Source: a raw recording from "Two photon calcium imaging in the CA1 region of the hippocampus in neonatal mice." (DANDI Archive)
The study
The authors image calcium by two-photon microscopy in hippocampal CA1 of unanaesthetised, head-fixed mouse pups aged 5 to 12 days, usually recording spontaneous movements too. They ask how pyramidal cell and inhibitory interneuron activity relates to the pup's own movements, and whether this changes with age.

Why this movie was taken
It is one of many recordings of spontaneous activity, not chosen for its content, and may be uneventful. The pup is a postnatal day 10 GAD-Cre mouse; a Cre-dependent virus injected into the ventricle at birth expresses axon-targeted GCaMP6s in GABAergic neurons. One grey panel shows its fluorescence in the CA1 pyramidal cell layer; brightening reports calcium rises in active inhibitory axons. No stimulus is given. Recorded movements: startle at 7.9 s, complex movements at 8.9-10.8 s, twitches at 24.4 and 47.4 s. The clip is a 59.53 s excerpt of 152 frames, about 0.39 s apart, each averaging two raw frames. Scale not recorded. The authors motion-corrected it, but body movements can still shift the focal plane. Edges were trimmed, with light smoothing, fixed contrast, 2x enlargement and no stated bleaching correction; the picture may be rotated or mirrored.

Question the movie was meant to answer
Does fluorescence of the labelled inhibitory axons change over the minute, where and when, and does any change relate to the pup's movements?

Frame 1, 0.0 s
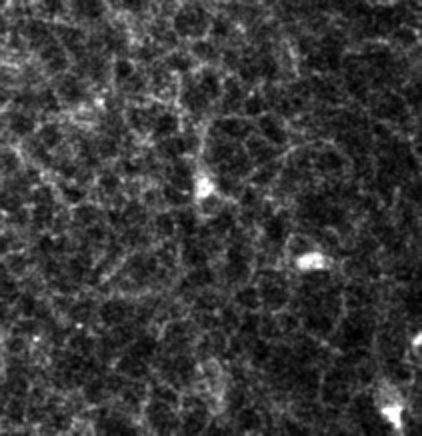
Inhibitory interneurons are threading their axons among CA1 pyramidal cells here, forming the network through which GABA controls when those cells fire. The unlabelled pyramidal cell bodies appear as rounded dark gaps, packed closely and outlined by a fine mesh of GCaMP-bearing fibres and small bright points, probably boutons. Such perisomatic axons come largely from basket cells in older animals, but this label covers GABAergic neurons generally and cannot identify the type. A few much brighter compact bodies, one with a process running away from it, are probably interneuron somata or proximal neurites that retain the sensor despite its axonal targeting.

When an interneuron fires, calcium enters its boutons and triggers GABA release, and GCaMP6s brightens and then fades over a second or more, so bursts should show but single spikes will blur together. In newborn rats, twitches and startles accompany hippocampal sharp waves, and stimulating the body surface can evoke them, so sensory feedback can reach this circuit [PMC10217913]. Perisomatic inhibition strengthens around postnatal day 10. The recording asks whether these axons respond to the pup's movements at that age.

At present, before the first recorded movement, the mesh is uneven but clearly traceable around many cells. One frame cannot show whether this is rest or ongoing firing, because brightness also reflects sensor expression and focus, so the bright bodies need not be active.

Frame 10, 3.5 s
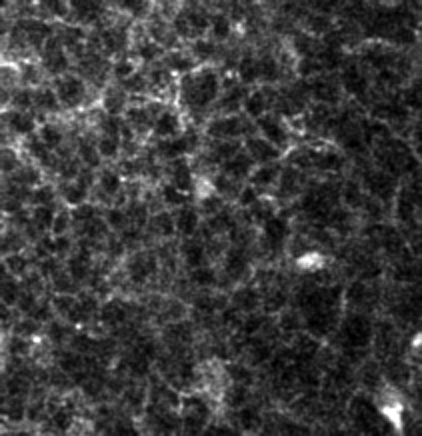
Calcium probably falls in two interneurons here while the inhibitory network around them shows no clear burst. The central bright body and the one nearby are strongest at about 0.8 to 1.2 s, and by 3.5 s each has lost roughly 30% of its brightness. The pyramidal-cell gaps and fibres around them keep the same pattern, so decay after firing explains the dimming more simply than a change of depth. The ring beside the second body dims with it, suggesting that ring and body are one soma, with thin labelled cytoplasm around an unlabelled nucleus.

Other axons change differently. The perisomatic mesh brightens by only about 5% overall, whereas the forked axon between pyramidal cells becomes much more distinct and gains about 60% in contrast. Several interneurons therefore seem to vary independently, although a small focus change could add to local differences. No movement is recorded yet, so this activity would be spontaneous.

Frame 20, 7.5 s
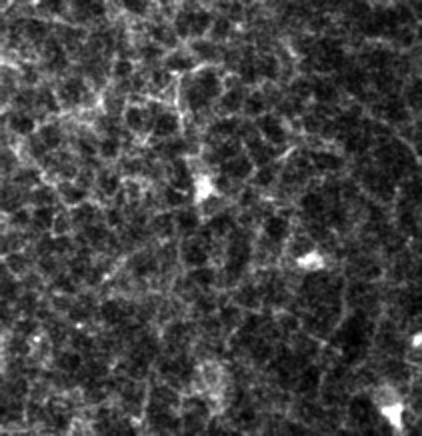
Calcium rises slowly in part of the inhibitory network before the startle, without an abrupt burst. The central bright body, probably an interneuron soma or proximal neurite, is faintest around 4.7 s and then brightens by about 70% to 7.5 s. The perisomatic mesh climbs with it, by about 15% over the same 3 s, and the second body regains brightness along with its thin ring from about 6.3 s.

The climb is slower than a single GCaMP6s transient, so repeated firing is probably building calcium step by step. Tissue drift is a weaker explanation, because the same pyramidal-cell gaps and axons stay in view and fibres and bodies brighten in place. Small focus changes could still alter individual fibres. This activity precedes the startle at 7.9 s, so it cannot be feedback from that movement.

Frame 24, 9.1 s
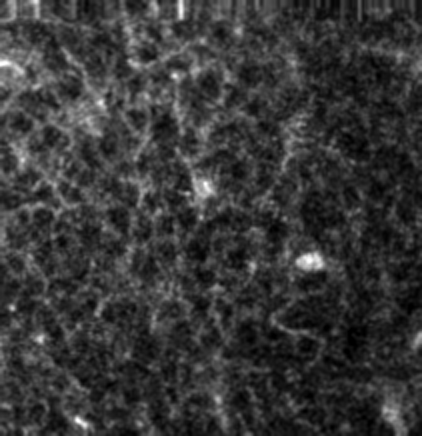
The inhibitory axons give no clear network-wide calcium response to the startle. At 7.9 s the mesh blurs and a single bouton-like point appears doubled, as expected if the pup's jerk moved the tissue between the two averaged raw frames. By 8.3 to 8.7 s most of the same fibres and cell outlines are back without a general brightening, although GCaMP6s should by then have revealed a strong shared burst. The bright body beside the thin ring looks slightly fuller after the startle; a small calcium rise or a depth change could explain that.

The larger change comes at 9.1 s, just after the complex movements begin. The central body and the one near the edge dim abruptly, while a kinked neurite and other fibres replace those seen at 8.7 s. Calcium decay cannot swap anatomy in 0.4 s, so the movement has probably carried a different depth into view. This loss of signal is therefore not evidence of silenced interneurons, and any response to this movement is hidden for now.

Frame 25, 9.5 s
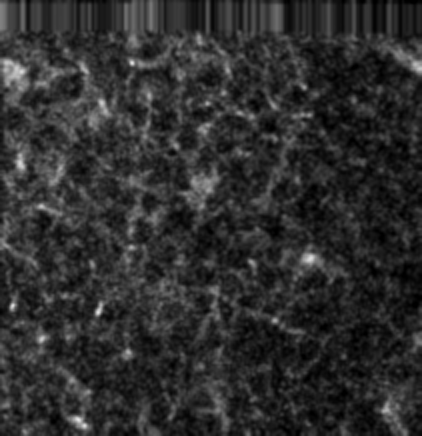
The pup's continuing movement is still displacing CA1, so the inhibitory axons are being sampled at a changing depth and their calcium cannot yet be read. The compact body that was still bright at 9.1 s shrinks and dims, the central one becomes a diffuse patch, and the kinked neurite breaks into a shorter segment. In the most altered region, long branches between pyramidal cells give way to short pieces, and a curved bright process is replaced by a broader patch, perhaps a soma or neurite cluster entering the plane. The wider filled margin shows that the tissue has also slid sideways.

The perisomatic mesh dims and loses its continuous outlines rather than brightening together. Firing could contribute to the few brighter segments, but fibres appear and vanish alongside them, which favours displacement. A network response could still be hidden, and is better judged once the same axons return after the movement.

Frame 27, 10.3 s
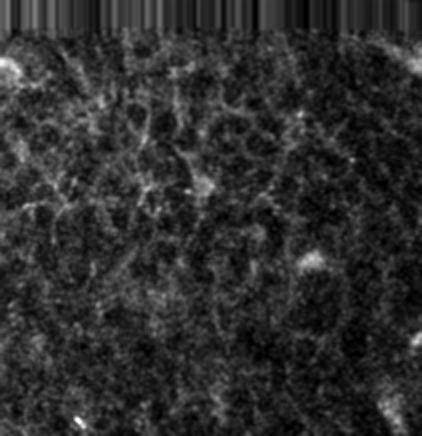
CA1 is still being displaced late in the complex movements, but part of the inhibitory network is coming back into a readable plane. At 9.9 s the tissue has slid further sideways, and a long axon that was fragmentary at 9.5 s runs unbroken between pyramidal cells. By 10.3 s part of that slide has reversed and the perisomatic mesh again outlines several dark cell bodies around this axon, while a branched neurite spreads nearby. The central patch tightens into a compact body with a process, favouring a return toward its focal level.

Recovery is uneven: farther away, the forked fibre and bright rods fade into diffuse grain, so the tissue has probably tilted or deformed. The edge patch narrows, then becomes a curved cap, suggesting that it and the curved process it seemed to replace are one structure cut at different depths. Slightly brighter mesh near the returning axons could include calcium entry, but they sharpen as they brighten, so focus remains the simpler explanation.

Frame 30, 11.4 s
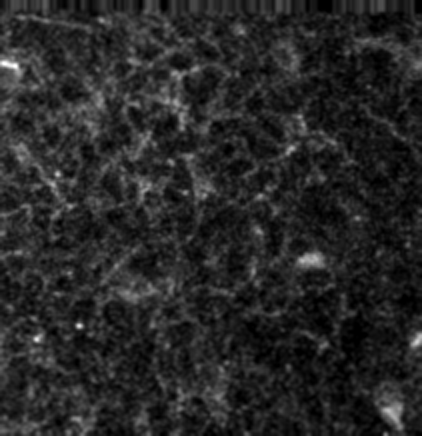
The inhibitory axons hold less calcium as the complex movements end at 10.8 s than they did before them. Most of the sideways slide reverses between 10.6 and 11.0 s, and by 11.4 s many of the earlier pyramidal-cell gaps and thin axons can be recognised again. Yet the perisomatic mesh is only a little over half as bright as at 8.7 s, and it falls by about 15% between 10.3 and 11.4 s. Because fibres are regaining sharpness as they dim, falling calcium is the likelier cause, so firing that was sustained before the movement has probably dropped. Its exact onset is hidden by the displacement, and one event cannot show that the movement caused it.

CA1 is still settling in depth: the edge structure goes from a curved cap to a diffuse patch at 11.0 s, then a thin bright rod at 11.4 s. The compact body stays in view and dims by about a fifth, giving no sign of a strong transient there.

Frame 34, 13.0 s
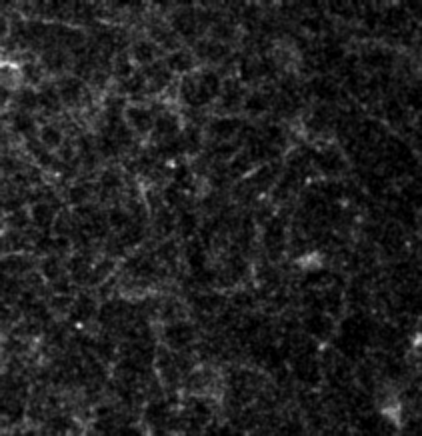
Calcium is probably clearing from the inhibitory network after the complex movements, with no new shared burst. The perisomatic mesh fades steadily, by about 17% between 11.4 and 13.0 s and in every part of the field. The compact body and the one near the corner lose about a quarter of their brightness, and the central body about a third. Several axons and the same pyramidal-cell gaps can be followed throughout, so a shared decline in axonal calcium explains this better than slow depth drift. It looks like the tail of the higher activity seen before the movement, since no rise has been visible since.

Some settling continues at first: the edge structure's bright rod becomes a curved cap at 11.8 to 12.2 s, bordering a dim rounded body that may be a soma. A distant bright point barely changes, so the fading is not a loss of signal everywhere. Nearby, one bouton-like point brightens from 11.8 to 12.6 s; local calcium entry or a small focus change could explain it.

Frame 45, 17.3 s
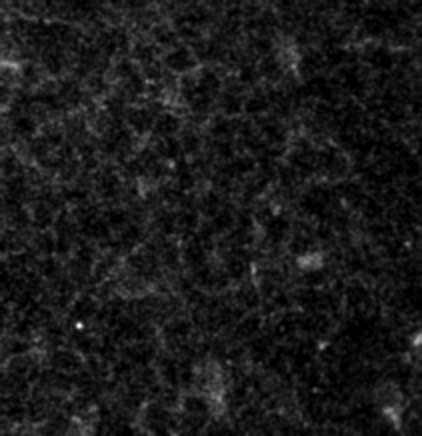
The inhibitory network settles into a quiet state, with no new calcium burst and no recorded movement. The perisomatic mesh goes on fading in all regions, more slowly each second, and levels off by about 16.5 s. Since 11 s the decline has followed a roughly exponential course with a time constant of 2 to 3 s. That is slow for a single GCaMP6s transient but fits calcium clearing while firing tapers.

The outlines around many pyramidal cells are hard to trace at 17.3 s because little signal is left, yet the same gaps and axons persist faintly beneath the noise. A distant bright point stays constant while the corner body and edge cap dim and the compact body loses about 15%. This selective loss in stable anatomy argues for falling axonal calcium rather than drift out of focus. Two diffuse bodies, probably somata or neurite clusters, stand out more as the fine axons fade.

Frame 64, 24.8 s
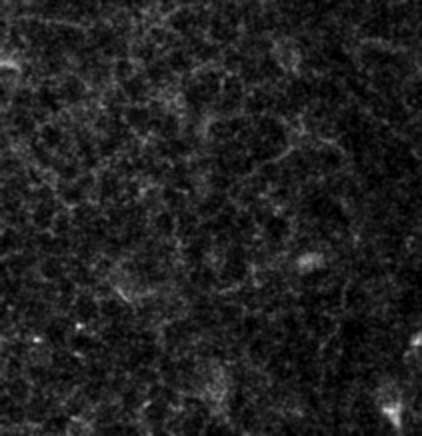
The inhibitory network produces a modest shared calcium rise during rest, well before the twitch at 24.4 s. From 17.7 to 20.5 s the perisomatic mesh brightens by about 30% in every part of the field, then loses part of this by 21.3 s. The body near the corner brightens about 2.5-fold and the compact body about 1.7-fold, both peaking with the mesh, as expected if several interneurons fire together. A steady bright point does not follow them. The forked axon and the longer axon beyond it stay in place and brighten roughly in proportion to the mesh, so depth drift is a poor explanation.

A second, smaller rise at 23.7 s, with a new bouton-like point, also precedes the twitch. By 24.8 s the mesh is unchanged while the compact and corner bodies dim. Nothing suggests a response yet, but 0.4 s is early for GCaMP6s to reveal its full size.

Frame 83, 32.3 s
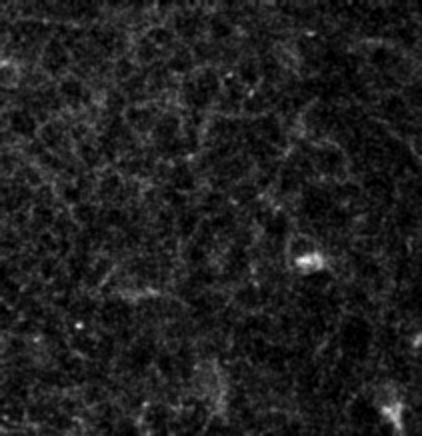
The inhibitory network shows no shared calcium response to the 24.4 s twitch, but rises together several seconds later. By 26.0 s, when a strong GCaMP6s response should still be visible, the perisomatic mesh is slightly dimmer, and the corner body fades until 27.2 s. From 26.4 to 30.0 s the mesh then brightens by about 27% throughout the field and the corner body nearly doubles, before the mesh falls back by 31.5 s. A peak more than 5 s after the twitch is too late for direct feedback, so this is probably spontaneous firing. Its size resembles the rise near 20.5 s.

The compact body follows its own course. It brightens over about 6 s to a maximum near 31.1 s and stays bright at 32.3 s, after the mesh has declined. The thin ring beside it brightens too, as in one soma filling with calcium, and nearby anatomy is steady. This neuron therefore probably keeps firing longer than the others; its slow climb is weak evidence for a twitch response.

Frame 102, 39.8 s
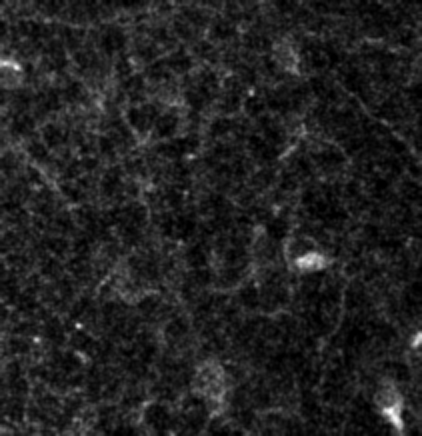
The inhibitory network stays at a low level for most of this movement-free stretch, then brightens together near its end. The perisomatic mesh makes only a small rise at 35.1 s and is low again by 36.3 s, when the corner body nearly disappears. From there to 39.4 s the mesh brightens by about 28% in every region, the corner body more than doubles and the compact body gains about 70%. The same pyramidal-cell gaps and axons remain in place, so several interneurons firing together is a better explanation than refocusing. With no movement recorded, that activity would be spontaneous, and it resembles the shared rises near 20.5 and 30.0 s.

At 39.8 s the corner structure is a bright process against a dim rounded body, resembling the edge cap and the ringed body. These are probably interneuron somata with sensor concentrated at one pole, perhaps in the proximal axon. That could explain why the pole is always brighter, while changes in its brightness still report calcium.

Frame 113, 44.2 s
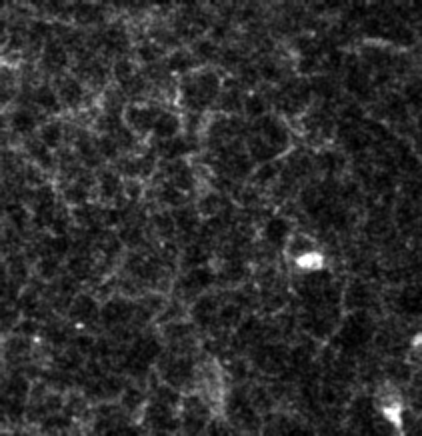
The inhibitory network begins a clear shared calcium rise. The perisomatic mesh strengthens only slightly to 43.4 s, then by about 26% within 0.8 s, so that by 44.2 s continuous fibres outline many pyramidal-cell gaps. Nearly the whole field takes part, and the forked and long distant axons brighten in place. That speed and spread fit many interneurons firing together and calcium entering their boutons as GABA is released. No movement is recorded nearby and the next twitch is at 47.4 s, so this activity is spontaneous.

The compact body has already brightened, mainly between 41.8 and 43.0 s, and then holds steady while the mesh rises, so this neuron was recruited earlier than most of the axons. The gaps brighten a little along with the fibres, as expected from labelled axons just above and below the plane. A change of focus would be expected to replace fibres rather than brighten the existing ones together, although it could affect a few of them.

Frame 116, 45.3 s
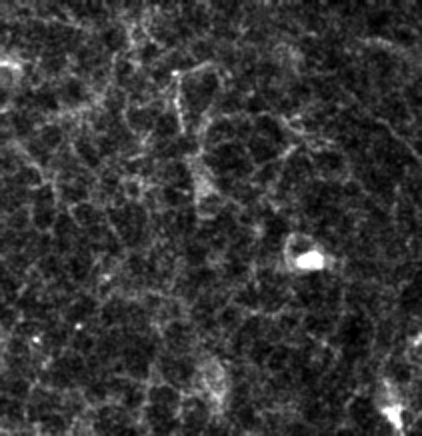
The shared calcium rise in the inhibitory network continues and recruits more neurons. The perisomatic mesh brightens by a further 20% between 44.2 and 45.3 s, by a similar amount in each part of the field. A beaded axon beside one pyramidal cell becomes much stronger, as do the forked axon, the distant long axon and the edge cap. These fibres occupy the same places as before, which favours calcium entry over depth drift.

A wedge between pyramidal cells, where the central body stood at the start, fills in steadily and gains about 70%, with a thin outline closing around a dark gap beside it. It is probably the same interneuron firing again after a long quiet period. The compact body, steady a second ago, now gains about a quarter and its ring becomes more complete, as expected for one soma filling with calcium. The next twitch has not yet occurred, so this activity is still spontaneous.

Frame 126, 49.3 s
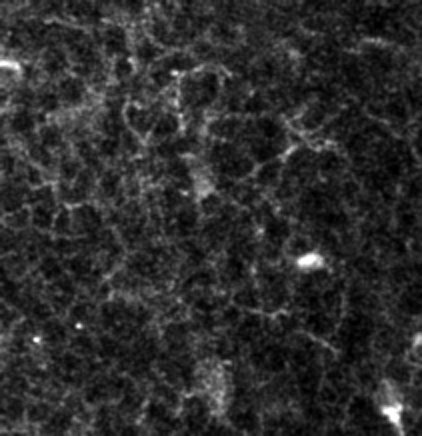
The shared inhibitory burst peaks before the twitch, and a second calcium rise follows it. The perisomatic mesh reaches a maximum at 46.1 to 46.5 s, about two thirds above its level at 43.4 s, and has lost about 15% by 47.3 s. After the 47.4 s twitch it climbs again, slightly by 47.7 s and by about 19% in all by 48.1 s, across most of the field, then falls to below the 47.3 s level by 49.3 s. The same axons brighten in place, so displacement does not explain it.

A rise within 0.8 s would suit sensory feedback reaching the interneurons. It cannot be told from coincidence here, because the larger rise at 44.2 s came without movement and the burst was still under way. The wedge, probably the central interneuron, stays bright from 46.1 to 48.1 s and then fades, while the compact body and its ring already decline as the mesh rises. The second peak therefore comes mainly from other axons.

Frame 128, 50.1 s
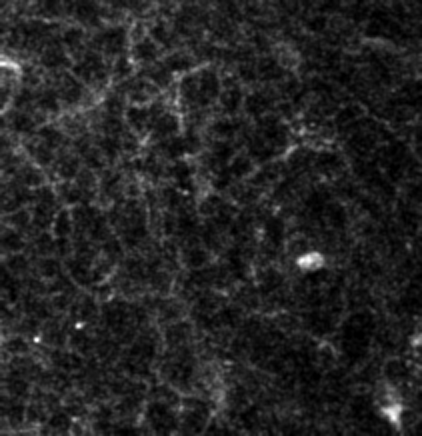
Calcium is clearing from the inhibitory network after the two-peaked burst. The perisomatic mesh loses about a fifth of its brightness between 49.3 and 50.1 s, by a similar fraction across the field, continuing the fall that began after 48.1 s. The time constant of roughly 1.5 to 2 s fits GCaMP6s as firing stops, and the second, post-twitch peak decays along with the rest of the burst.

The fibres fade in place: the outline of a heart-shaped pair of pyramidal-cell gaps and the beaded axon are fainter at 50.1 s but still there, and the forked axon keeps its shape. The wedge loses more than a third of its signal, and the compact and corner bodies lose between a fifth and a third, so these neurons are falling quiet together. The edge cap curves around a dark interior, which supports the view that it is part of a labelled soma's rim. Two bouton-like points stay bright, so signal is not lost everywhere.

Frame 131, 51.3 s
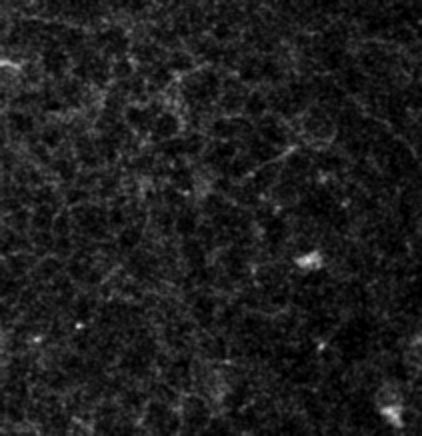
The inhibitory network returns toward its quiet level, with no new calcium burst nearly 4 s after the last twitch. The perisomatic mesh loses about another fifth between 50.1 and 51.3 s, but the decline is now slowing, as expected at the tail of a calcium transient. The mesh is close to its brightness at 17.3 s, so firing in most of these axons has probably stopped.

The fading happens in place. The outlines of the pyramidal-cell gaps break up as their signal sinks into the noise, yet they and the forked axon remain as prominent relative to the mesh as before. The compact body and edge cap each lose nearly 30%, and the wedge is now only a faint patch. Small differences between single frames, such as a fibre that seems to close or open, are within what so little signal would produce and need no change of depth.

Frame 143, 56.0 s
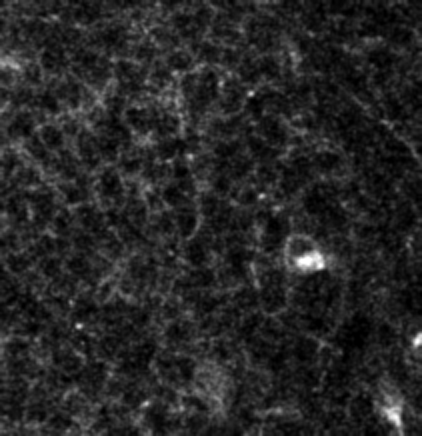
The inhibitory network produces another shared calcium rise during rest, smaller than the one that began at 43.8 s. The perisomatic mesh stays at its quiet level to about 54.0 s, rises gently to 55.2 s and then by about 23% within 0.8 s, in every part of the field. The corner body brightens by more than half in that final step and the long distant axon strengthens with it, so several interneurons are probably firing together. No movement is recorded after 47.4 s, so this activity is spontaneous.

The compact body starts earlier: it brightens from 54.0 to 54.4 s, its ring emerging with it, and strengthens again with the mesh, so that by 56.0 s it is more than twice as bright as at 54.0 s. It also led the mesh before the earlier burst, so this neuron may be recruited early. Existing gaps and fibres brighten in place, which makes calcium a better explanation than depth drift, although single fibres may shift slightly.

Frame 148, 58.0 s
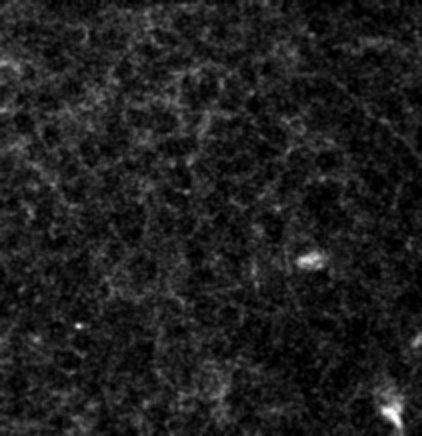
The shared calcium rise in the inhibitory axons peaks at about 56.4 s and clears by 58.0 s, a time course that fits a spontaneous GCaMP6s transient. The perisomatic mesh loses about a quarter of its brightness over those 1.6 s, by nearly the same fraction in every part of the field. The long distant axon rises to 56.4 s and fades with it, and the compact body loses almost half its signal as its ring thins. With no movement recorded nearby, interneurons firing together during rest is the best explanation.

Neurons differ in how they recover: the corner process dims only slightly and so probably keeps firing or clears calcium more slowly. The pyramidal-cell gaps and main axons stay in place through the rise and the fall, so depth drift is not needed to explain the event. Its peak remains well below that of the burst between 43.8 and 50 s.

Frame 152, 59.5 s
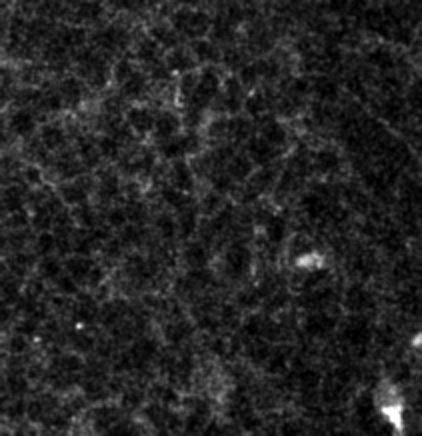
The inhibitory network is becoming active again as the minute ends. After a low at 58.0 to 58.3 s the perisomatic mesh brightens by about 20% by 59.5 s, in every part of the field, though still below its 56.4 s peak. The corner body gains about a third and the compact body about a quarter as part of its ring returns, and an upright axon segment beside a pyramidal cell, the beaded axon seen earlier, becomes bright again. Calcium is therefore probably rising in several interneurons together, without any recorded movement, and the clip stops before the rise can be followed.

Across the minute the axons were often active together. No shared rise convincingly followed the startle or the 24.4 s twitch; activity had dropped by the time the axons could be read after the complex movements; and a second peak followed the 47.4 s twitch within an already active period. Most shared rises came without movement. Four movement events are too few to settle whether movement recruits or quiets this inhibition.

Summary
GABAergic interneurons spread axons among CA1 pyramidal cells, whose unlabelled bodies appear as dark gaps. When these axons fire, calcium enters their boutons, releasing GABA and brightening GCaMP6s. The perisomatic mesh is bright from 0.0 s, climbs slowly to 8.7 s, and shows no clear step at the startle (7.9 s). Complex movements then displaced CA1 and hid the axons (9.1 to about 11 s). When they could be read again the mesh was little more than half as bright (11.4 s), and it decayed to a quiet level by about 16.5 s. Modest shared rises of about 30% followed at 20.5, 30.0 and 39.4 s. The largest isolated event began at 43.8 s, peaked at 46.1 s and again at 48.1 s, and cleared by about 52 s. A smaller one peaked at 56.4 s, and another was starting at 59.5 s. Outside 9 to 11 s the same gaps and axons stay in view, with only slight settling to about 13 s, so most of these changes are better explained by calcium than by depth drift.

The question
Yes, fluorescence changed clearly, mostly together across the whole mesh and in several interneuron bodies, and between the quiet and most active periods it more than doubled. The link to movement is weak. The startle brought no clear added rise (8.3-8.7 s), though activity was already high. Any response during the complex movements is hidden, but the mesh afterwards was much dimmer than before. The 24.4 s twitch had no response by 26.0 s. After the 47.4 s twitch the mesh rose by about 19% by 48.1 s, which would suit feedback, but it fell within a burst that began 3.6 s earlier without movement. The rises at 20.5, 30.0, 39.4 and 56.4 s were not close to a preceding movement. Four movement events cannot establish a relation, weak or single-axon responses remain possible, and age effects cannot be judged.

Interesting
1. Interneurons fire together repeatedly at rest, with peaks about 10 s apart (20.5, 30.0, 39.4, 46.1-48.1, 56.4 s) and a smaller one at 35.1 s. Distant parts of the mesh rise together while a steady bright point does not. Confidence is high that the rises are shared and low that they are rhythmic; longer recordings with simultaneous field potentials would test both.

2. Inhibitory axon activity may drop around complex movements: the mesh was at its brightest at 8.7 s and about 56% of that at 11.4 s, still falling. The movement, a change of state or chance could each explain it. Confidence is low from one event; aligning many movements, with a calcium-independent second fluorophore to correct for displacement, would decide.

3. Some labelled somata concentrate sensor at one pole: the compact body borders a thin ring (0.0, 46.1 s) and the edge cap curves over a dim interior (49.3 s). Ring and compact body brighten and dim together, as in one cell, and the pole could be where the axon emerges. Confidence is moderate for the polarity, low for the cause; ankyrin-G staining and a z-stack would test it.

